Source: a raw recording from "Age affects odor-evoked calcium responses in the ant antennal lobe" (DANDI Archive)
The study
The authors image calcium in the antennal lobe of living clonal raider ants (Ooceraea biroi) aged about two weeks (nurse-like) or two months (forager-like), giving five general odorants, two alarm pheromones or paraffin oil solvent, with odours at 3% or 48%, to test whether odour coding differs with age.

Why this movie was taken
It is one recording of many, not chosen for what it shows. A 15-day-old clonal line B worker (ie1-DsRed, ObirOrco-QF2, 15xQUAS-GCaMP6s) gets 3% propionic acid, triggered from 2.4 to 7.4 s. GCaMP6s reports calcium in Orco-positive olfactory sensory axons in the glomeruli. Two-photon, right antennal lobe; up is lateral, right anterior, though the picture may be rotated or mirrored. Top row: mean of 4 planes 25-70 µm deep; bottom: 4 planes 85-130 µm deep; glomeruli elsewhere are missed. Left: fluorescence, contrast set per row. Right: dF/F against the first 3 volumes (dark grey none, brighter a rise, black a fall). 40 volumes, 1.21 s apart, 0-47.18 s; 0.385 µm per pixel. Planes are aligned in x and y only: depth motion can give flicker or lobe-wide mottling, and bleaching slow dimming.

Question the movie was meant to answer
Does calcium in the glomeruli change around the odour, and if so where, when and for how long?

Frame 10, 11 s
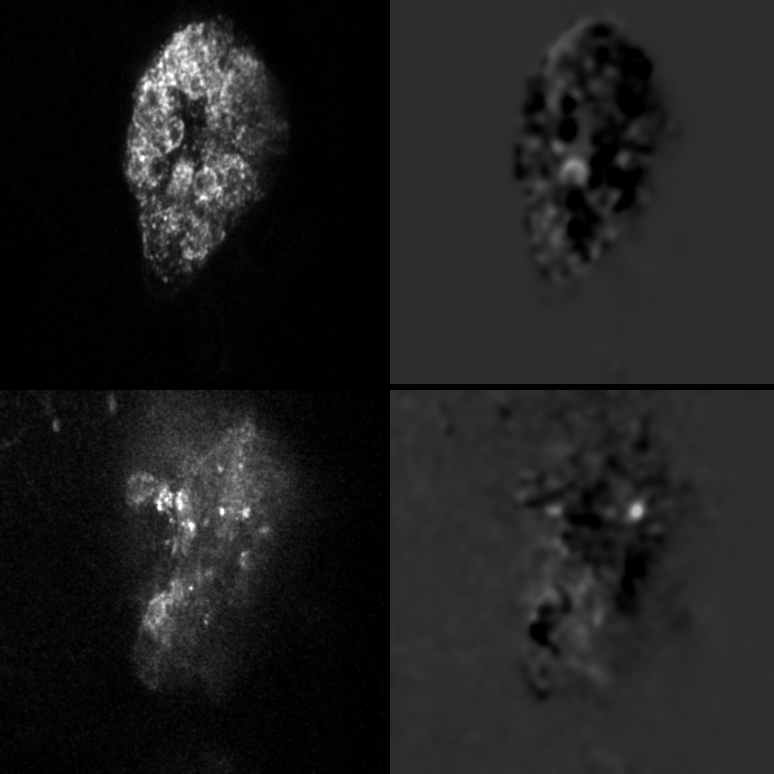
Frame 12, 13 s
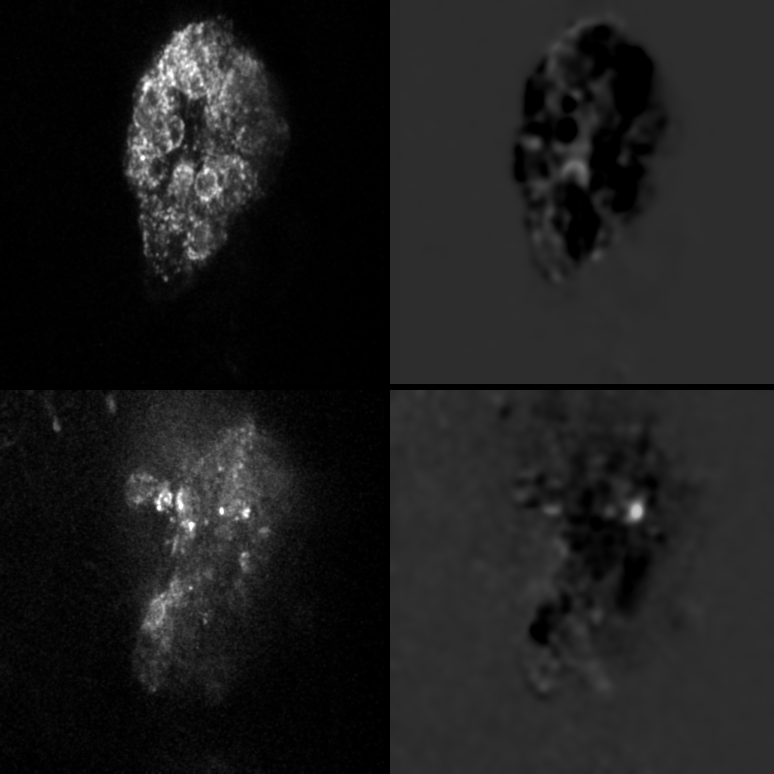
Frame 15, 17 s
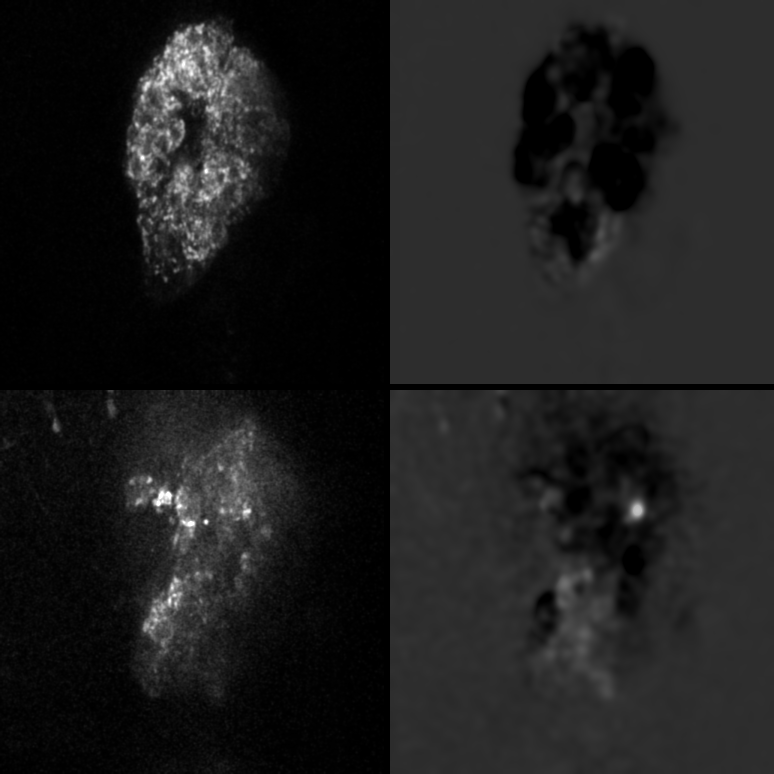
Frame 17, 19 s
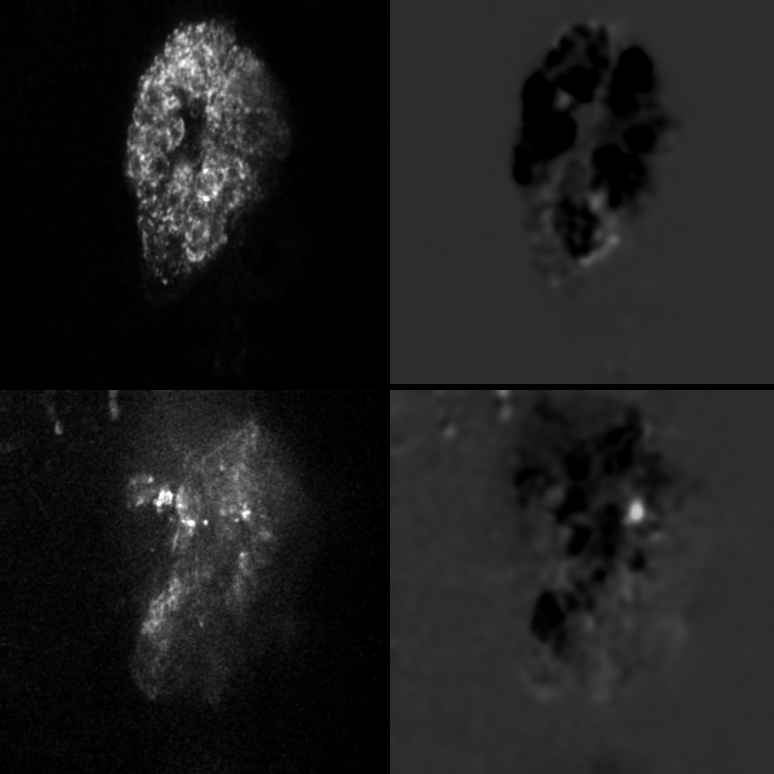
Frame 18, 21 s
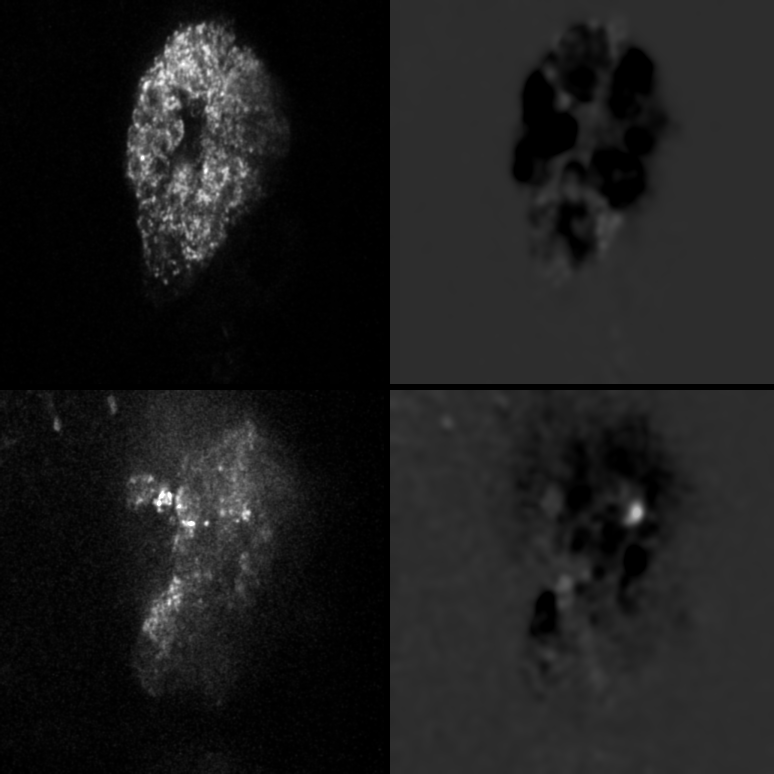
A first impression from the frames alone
The flank that dims first also recovers first; the later one stays low. Seen: at 10-11 s falls merge on one flank (about 20% down against 11% opposite), and the other flank catches up by 13 s. From 24 s the first flank recovers and is within about 8% at the end, while rounded falls opposite stay 16-19% down at both depths. Some glomeruli next to the early flank's lower part also stay dark, so the split is by glomerular group, not a clean left-right gradient. Inference: receptor classes, or the interneurons acting on them, may have distinct onset and release times, so glomeruli could be sorted by inhibition kinetics.

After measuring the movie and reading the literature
Acid odour dims ant glomeruli; recovery differs regionally
After a puff of propionic acid, resting calcium signal fell across much of the smell centre in 4 of 4 recordings from two ants; in one ant (2 of 2 recordings) one side of the lobe sank faster and climbed back while patches opposite stayed low, and in the second ant this split in recovery was weak.

Propionic acid is followed by a large loss of resting GCaMP signal in the sensory axons of this ant's antennal lobe: shallow fluorescence is down about a quarter at 17 s and back to 0.94 by the end. The first reader's flank contrast is real here, but parts of it need narrowing.

The tests that would settle cause could not be run: there was no solvent trial, structural channel, unaveraged stack or pharmacology. What follows is what is seen.

The main hazard is focus. The lobe jumps between two depth states, and one jump falls inside the baseline. Comparing like with like, the right upper flank sinks to 0.68-0.70 and returns to 0.93-1.00, whereas the left upper glomeruli sink to 0.63-0.66 and stay there, in each state separately. Recovery maps from the two states agree (0.87). Averaging four planes could mix glomeruli during depth shifts; this makes it an unlikely cause of the split, though slow deformation remains possible.

In this ant the flanks begin to fall together, then differ in speed: 15% loss at 9.2 against 11.1 s. In the second ant the left also starts 1.5-1.7 s later. 'First down, first up' is not a rule: across blocks it is weak or reversed, and the right lower cluster falls early and stays low.

The fall appears in 4 of 4 propionic acid movies from two ants and 0 of 2 other-odour movies. The right flank outpaces the left upper region in 4 of 4, but the beside-core glomeruli in only 3 of 4. The recovery split is strong in this ant's 2 movies and weak in the second ant's 2 (0.07 against 0.02; 0.10 against 0.03). Against a spatial null, recovery maps repeat within each ant (0.77, 0.74) but not between ants (0.12, 0.20), while early-depth maps do carry over (0.41, 0.48).

I infer odour-specific inhibition of sensory terminals with regional rates. Receptor inhibition, interneuron feedback, acid acting on the indicator, and regional rebound remain untested alternatives.

The source paper mentions a very small negative deflection to propionic acid in two glomeruli; passages read do not describe the broad fall or its recovery, and responder counts look for rises. In flies, inhibition of Orco terminals is known to be global plus glomerulus-specific and to outlast the odour (PMC6957311). What is left as new is an ant, a calcium fall to this acid, and its regional speeds. Sorting glomeruli by suppression speed is worth testing; sorting by release is supported within an ant, not between ants.

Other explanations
(a) Depth motion, tilt, or plane averaging as the cause of the split: about 0.1. Each row averages 4 planes 15 µm apart, so depth movement can change which glomeruli are summed. Against it: the split appears separately in both focal states, recovery maps agree (0.87), and the same-ant repeat, with steadier focus to frame 18, shows it. Not excluded: slow deformation within a state; unaveraged planes were not available. (b) Bleaching: about 0.03 for the fall (fast, partly reversible, absent with ethylpyrazine); slow drift of about 5-17% in controls could deepen 'stays low' regions and mask recovery. Baseline brightness does not predict recovery (rho -0.10 to 0.04). (c) Acid acting on GCaMP or axons: about 0.17. GCaMP is pH sensitive and propionic acid permeates membranes (established knowledge); the brain is under perfused saline with parafilm over the head, which makes direct exposure less likely but does not exclude it. (d) Common fall plus later regional excitation or rebound: about 0.1; Bottom overshoots to 1.08.

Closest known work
Nearest: PMC6957311 (opened in passages), Drosophila chloride imaging. Same: odour-evoked inhibition in Orco sensory terminals that is global plus glomerulus- and odour-specific, slow, and outlasts the odour (full recovery not before 120 s); acetic acid raises antennal chloride without a calcium response in Orco-labelled neurons. Differs: fly, chloride indicator, no fast-release versus held-low regional split in calcium in the passages read. Left as new: an ant, a fall in calcium to propionic acid over most of the sampled lobe, and its regional speeds, with a recovery split in one ant. PMC11265976 (opened in passages): same dataset; small negative deflection in two glomeruli. PMC5676773 (opened in passages): odours reduce constitutive receptor activity in fly sensory neurons; no acid or regional recovery found. PMC5960692 (opened in passages): post-odour calcium patterns in fly sensory axons are reproducible and unlike odour-period patterns; not acid suppression. PMC4994068 (search abstract only): presynaptic GABA receptors shape timing in fly terminals. PMC13733831 (abstract only): developing O. biroi sensory neurons are spontaneously active; whether adults are is not tested there.

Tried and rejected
Naive first-three-frame baseline: rejected, it mixes two focal states. Lobe-wide 'early fall predicts early recovery': weak or inconsistent (-0.23 to 0.26); controls give 0.37 and 0.27, and raw early F against recovery gives -0.39 to -0.63 in propionic acid and -0.69, -0.55 in controls, so it is not diagnostic. Cross-ant recovery map: no match above the spatial null. Gains from the minimum are biased upward, so fixed, focus-screened windows replaced them; the left regions and right lower cluster then show -0.14 to +0.03 outside the main movie. In the repeat trial the onset difference is 0.0 s, range -0.28 to 0.76 over placements; beside-core glomeruli are later in only 3 of 9 placements in rec_16035484. Cross-ant regions are translation-aligned only. Repeated or spliced frames: none; saturation 0.05% of pixels. The lobe-mean measure does find a visible positive case, the ethylpyrazine deep rise to 1.45.

